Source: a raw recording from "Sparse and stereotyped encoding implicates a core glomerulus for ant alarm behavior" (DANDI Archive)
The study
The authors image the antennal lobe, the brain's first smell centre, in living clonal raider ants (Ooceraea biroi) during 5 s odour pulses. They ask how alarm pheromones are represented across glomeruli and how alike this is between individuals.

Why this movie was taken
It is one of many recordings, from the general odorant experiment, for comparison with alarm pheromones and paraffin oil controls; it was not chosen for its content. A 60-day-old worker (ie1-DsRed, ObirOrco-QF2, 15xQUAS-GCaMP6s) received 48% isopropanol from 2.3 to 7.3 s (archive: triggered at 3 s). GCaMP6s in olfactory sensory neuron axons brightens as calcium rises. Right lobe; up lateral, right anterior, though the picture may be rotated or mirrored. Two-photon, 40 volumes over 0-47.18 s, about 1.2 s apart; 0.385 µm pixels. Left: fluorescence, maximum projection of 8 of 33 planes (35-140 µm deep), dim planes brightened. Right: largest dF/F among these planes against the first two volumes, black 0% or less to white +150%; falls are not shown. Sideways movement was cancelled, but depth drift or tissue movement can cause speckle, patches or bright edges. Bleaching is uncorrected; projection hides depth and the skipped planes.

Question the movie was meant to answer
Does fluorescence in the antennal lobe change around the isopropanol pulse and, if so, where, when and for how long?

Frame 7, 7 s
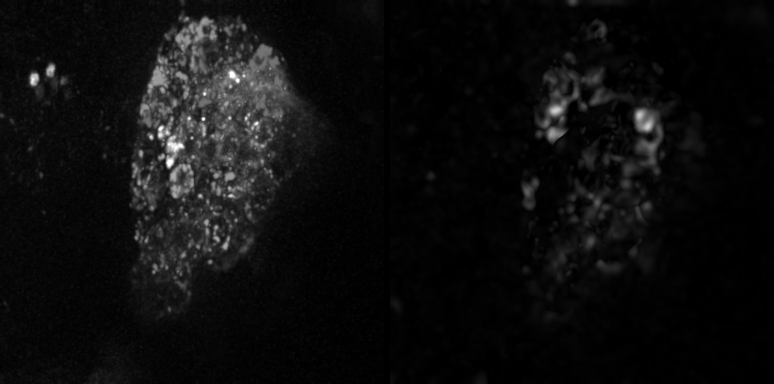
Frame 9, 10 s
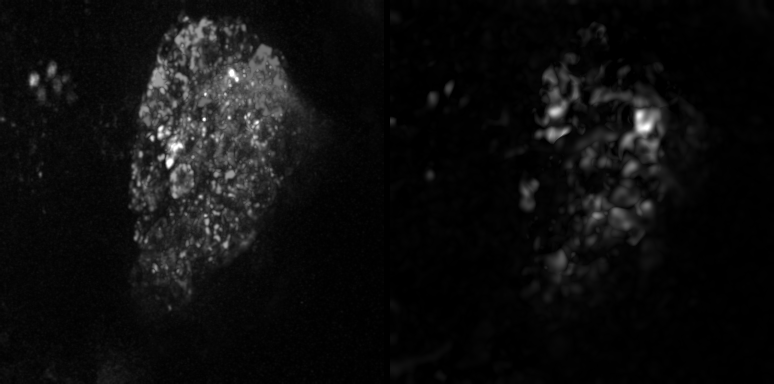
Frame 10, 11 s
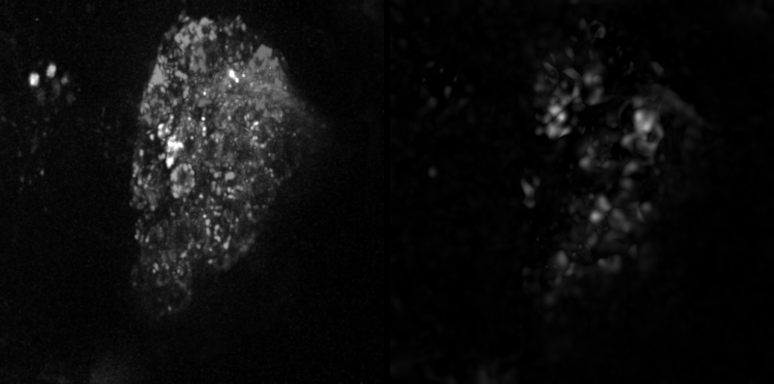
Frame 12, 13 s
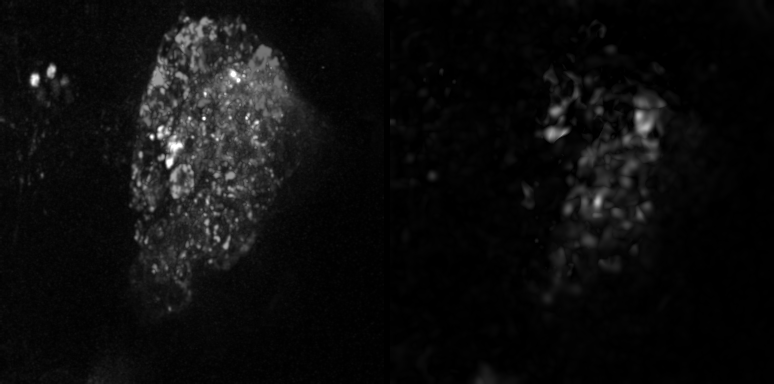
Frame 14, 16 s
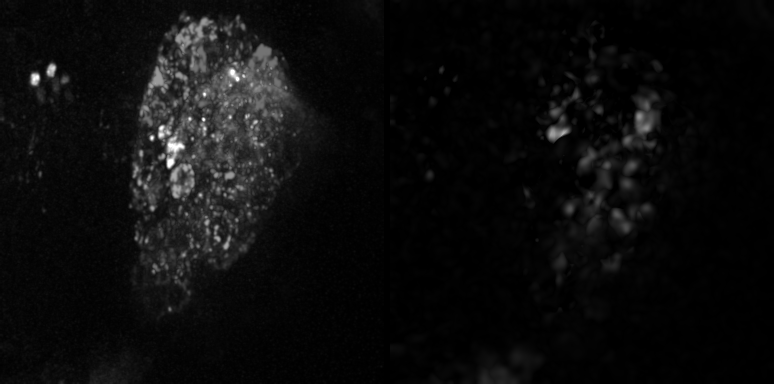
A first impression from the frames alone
One probable isopropanol-recruited input builds late in the pulse and outlasts it. Seen: a compact patch fills in at 6 s, strengthens through 7-8 s, is strongest at 10 s (about 2.5 s after the pulse), steps down from 11 to 18 s and is nearly gone at 19 s. It fills as a unit in one place, and the excursions at 21, 38, 44 and 46 s do not bring it back. Established: axons carrying one receptor converge on a glomerulus, and GCaMP6s lags calcium. Inference: one or a few receptor types respond. A peak this late suggests slow odour arrival or clearance, or receptor firing that continues after the pulse, more than sensor lag alone.

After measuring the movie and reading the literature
Isopropanol lights one anterior patch, which fades slowly
In one ant, a spot about 9 micrometres across at the front of the smell centre brightened within a few seconds of isopropanol and faded over about ten seconds after the pulse, in two of two isopropanol trials (weaker in one); no odour-free control was available, and slow responses of this kind are ordinary in this preparation.

Three decisive tests could not be run: a paraffin oil or blank trial, separate planes, and odour measurement at the antenna. What follows is about one ant.

The patch is real. At the anterior side of the lobe a spot about 22 px (8.5 µm) across is flat at 3.6 s, rises to 36% dF/F at 6.0 s, 67% at 7.3 s and 94% at 9.7 s, and falls to 21% at 19.4 s and 10% at 21.8 s. Raw fluorescence reaches 1.48 times baseline while the surroundings reach 1.09. Local shift is 0.3 px or less, and removing lobe mean and image correlation leaves the response. The excursions at 21, 38, 44 and 46 s leave the patch at 10-16%. Both panels are maximum projections, so two depths could be merged, and a pulse-locked depth shift is unlikely but not excluded.

In the same ant's second isopropanol trial (1 of 1), the matched place rises from 4.8 s, peaks at 36% at 7.3-8.5 s and decays with a constant of 6.7 s, against 7.8 s here. The response maps correlate 0.40, against 0.07-0.15 for mismatched or late windows. Against this, the repeat is weaker, and the posterior and central sites drop from 32-46% to 3-6%. In two other ants the place scaled from the lobe outline shows nothing (9% and 15%), though movement makes that test weak.

The late peak is less secure. The signal is a plateau near 60-67% from 7.3 to 13.3 s with one higher volume at 9.7 s; that volume survives the regression but appears in 1 of 2 trials.

The best explanation is stimulus-locked calcium in axons of one glomerulus, or two adjoining ones (inferred). An air-switch response or spontaneous event is open: ethylpyrazine in this ant gave a slow, non-decaying rise in the area, in a movie whose image changed at 4.8 s.

Slow kinetics need no special receptor. 4-methyl-3-hexanol in another ant peaks at 9.7-13.3 s with decay constants of 12-17 s. The group's follow-up, the nearest paper opened, measures peaks in frames 9-14, about 9.7-15.7 s here, and reports broad isopropanol responses, much weaker in old ants. Caption and archive pulse times differ by 0.7 s. Odour clearance, GCaMP6s decay and continued firing cannot be separated.

The source paper could not be opened. Prolonged odour responses are known in fly receptor axons and ant projection neurons. New here is only one unnamed patch's course in one ant: sound, ordinary, low interest.

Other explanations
1. Air-switch, solvent or mechanosensory response (about 10%): untested here, and it would repeat equally. The related paper checked each ant with paraffin oil for constant baseline, which argues against it. 2. Depth drift, movement or projection (about 8%): the right panel takes the largest dF/F over planes, so it only selects rises and can join two depths into one patch; the left is also a maximum projection with dim planes brightened. A pulse-locked depth shift could therefore bring puncta into focus in both. Against: annulus correlation stays high while the patch is bright and is lower (0.80-0.85) at 20-29 s when it is gone; regression leaves it. The non-repeating posterior spots show that some local rises in this movie are not reproducible. 3. Spontaneous activity (about 7%): same-ant ethylpyrazine gives a slow non-decaying rise in the area, and the lower posterior spot here stays near 70% almost to the end. Against: similar timing in 2 of 2 isopropanol trials. 4. Neural persistence versus odour clearance versus sensor decay: cannot tell. Slow rise and decay with 4-methyl-3-hexanol in another ant (1 movie, peaks 9.7-13.3 s, tau 12-17 s in three fitted sites) favours shared causes.

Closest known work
Nearest: PMC11265976 (opened): same group, species, indicator, odour and 48% dose; isopropanol often gives very broad responses in young ants, mean response >57-fold lower in old ants, and peaks are measured in frames 9-14. Differs: separate dataset (DANDI 000773); no description of this patch's kinetics was read. Left as new: only the position and time course of one unnamed patch in one ant. PMC2841603 (opened passages): Camponotus fellah projection neurons, some glomeruli peak several hundred ms after a 1 s pulse and return over several seconds; differs in species, cell type, dye and odours. PMC5960692 (opened passages): Drosophila ORN axons show on, off and prolonged responses to 10 s odours with PID-checked near-rectangular pulses, so prolonged receptor-axon calcium without marked odour lag is known. PMC13733831 (abstract opened): spontaneous OSN calcium activity in pupae of the same species; bears on the spontaneous rival only.

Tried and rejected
Late peak as a reproducible property: rejected, 1 of 2 trials and a single volume. My first thought that it was a lobe-wide bump is withdrawn: it survives regression on lobe mean and image correlation. The posterior spots as reproducible isopropanol sites: not supported, 46 to 5% and 40 to 3% in the repeat. Exponential fits for the upper posterior spot, the second anterior site in the repeat and one 4-methyl-3-hexanol site ran away to near-linear solutions and are not used. Whole-lobe registration between same-ant movies was poor (r=0.54 and 0.41), so local template matching was used (r=0.76 and 0.64); in the repeat, moving the disc by 6 px keeps 24-33%, by 12 px diagonally 4-31%. Ethylpyrazine as an odour-specificity control: rejected, its lobe image correlation falls to about 0.45 from 4.8 s. Other isopropanol ants as replicates: weak, image correlation falls to 0.44 and 0.24 and dF/F flickers.

